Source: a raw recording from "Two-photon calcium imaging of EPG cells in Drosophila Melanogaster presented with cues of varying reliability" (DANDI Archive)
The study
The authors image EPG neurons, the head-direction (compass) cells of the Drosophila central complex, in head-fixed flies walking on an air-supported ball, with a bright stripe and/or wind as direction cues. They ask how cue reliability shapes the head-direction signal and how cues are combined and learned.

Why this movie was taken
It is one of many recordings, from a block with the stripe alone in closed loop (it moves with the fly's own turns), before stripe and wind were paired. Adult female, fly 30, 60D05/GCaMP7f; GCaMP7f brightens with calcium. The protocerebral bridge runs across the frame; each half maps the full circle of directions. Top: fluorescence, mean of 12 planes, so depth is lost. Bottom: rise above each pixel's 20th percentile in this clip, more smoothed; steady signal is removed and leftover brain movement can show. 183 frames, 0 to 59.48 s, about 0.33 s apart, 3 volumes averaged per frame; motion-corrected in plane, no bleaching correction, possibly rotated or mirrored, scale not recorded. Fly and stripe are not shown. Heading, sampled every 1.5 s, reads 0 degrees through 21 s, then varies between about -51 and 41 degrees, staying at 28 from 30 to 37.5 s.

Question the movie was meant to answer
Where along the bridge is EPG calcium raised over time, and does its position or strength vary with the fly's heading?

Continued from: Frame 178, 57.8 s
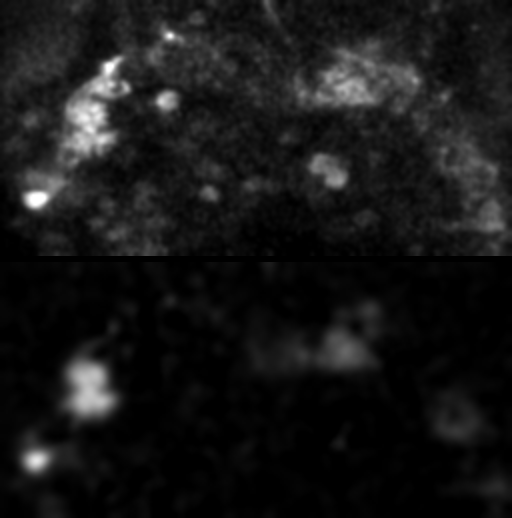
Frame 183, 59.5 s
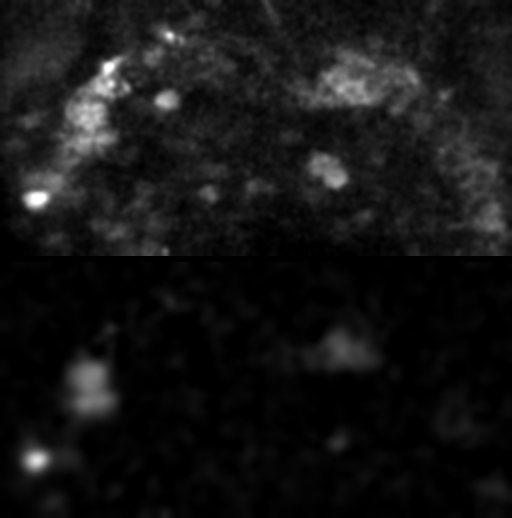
The EPG bump keeps losing gain without changing direction, continuing the decline that began at 56.2 s. GCaMP7f falls gradually in the middle of the brighter limb, in the raw signal too. The diffuse limb recovers slightly at 58.2 to 58.5 s, then dims. Both main peaks stay put and remain above baseline at 59.5 s, unlike the collapse by 37.3 s. Heading reads 13 degrees at both 57.0 and 58.5 s, so a still direction signal with waning drive fits. The paired round bodies stay fairly steady, so a depth shift explains this poorly; walking is not shown.

The midline trail and the ring farther out weaken by 58.8 s, so the bump also narrows. The outer tip stays bright as that trail disappears, so bump position alone does not set its brightness.

Across the clip, EPG calcium follows turning in strength better than in position. Bump strength is high when heading is changing and low when it is constant. From other work, one glomerulus spans roughly 45 degrees [PMC10881393], so the mostly small shifts suit the limited heading range. The large displacement after 27.8 s and its loss during fixed heading do not.

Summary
EPG neurons hold the fly's heading as one calcium bump, which the bridge shows as a matched pair, one per half. From other work, recurrent excitation sustains the bump, turning input shifts it and visual input anchors it. While heading read 0 degrees, no convincing pair rose above baseline. A pair switched on at 21.9 s, midway along the brighter limb and in the inner, upper part of the diffuse limb. From then on the two halves moved together along the bridge, as one rotating bump should. Most shifts were small and reversible, but at 27.8 s the bump jumped by more than 100 degrees of the map. With heading fixed at 28 degrees from 30 s, it faded, reappeared near its first position at about 34 s, then collapsed between 36.3 and 37.3 s. It returned by 38.9 s. Small shifts followed around 39.9, 41.2, 43.5, 48.0 and 53.6 to 54.6 s, and calcium waned from 56.2 s. The brain moved slightly as the bump came on at 21.9, 34 and 38.9 s. That probably marks fly movement, but does not account for the bridge signal, since similar earlier brain movements left the bridge nearly unchanged. Walking is not shown.

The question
The movie answers this partly. It shows where calcium rises: midway along the brighter limb and in the inner, upper part of the diffuse limb, except from 27.8 to about 33 s, when it lay farther in along the first and farther out along the second. Strength varies clearly with turning. It is near baseline at 0.0 and 37.3 s, when heading is constant, and strong at 26.5 s; across the clip it rises with the change in heading between readings (rank correlation 0.82, and 0.70 after 22 s). Other work also finds stronger bumps at higher rotational speed [PMC9729112]. The link is loose at times: the bump stays fairly strong at a steady 7 to 8 degrees around 50 to 52 s. Position follows heading only weakly. Before 27.5 s and after 38.5 s it shifts with the same sign as in this fly's stripe-and-wind recording and two other flies, but the relation is loose (correlation about -0.4) and amounts to about a quarter of the recorded turn. The jump at 27.8 s goes against that sign, and the 45 degree turn by 45.0 s moves the bump hardly at all. Heading read every 1.5 s may miss brief turns, and a steady weak bump would be subtracted.

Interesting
1. The bump jumps by over 100 degrees at 27.8 s and comes back at about 34 s, when no turn is recorded. The compass may have slipped against the stripe and then been pulled back to its anchor, as weakly learned visual input would allow. The displacement is clear at 28 to 31 s; the return is less certain, because brain movement brackets it. Test: align the bump to the full-rate heading and stripe position, and compare early with late trials.

2. The bump collapses and returns near the same sites with only about 4 degrees of turn recorded by 39.0 s. The network may keep direction at low gain, or the stripe may restore it. Return is clear; mechanism is uncertain. Test: align calcium to ball speed, and remove the stripe during stillness.

3. The outer tip follows bump position while the bump is strong, brightening when the bump moves outward in its limb, yet stays bright at 59.5 s as the bump fades. Its sharp dips at 28.4, 43.5, 48.7 and 55.6 s occur together with a round body outside the bridge, so those are brain movement. It is probably an edge glomerulus or a neurite of EPG cells seen through a changing depth. Test: inspect single planes with a calcium-insensitive red marker, and trace the structure.

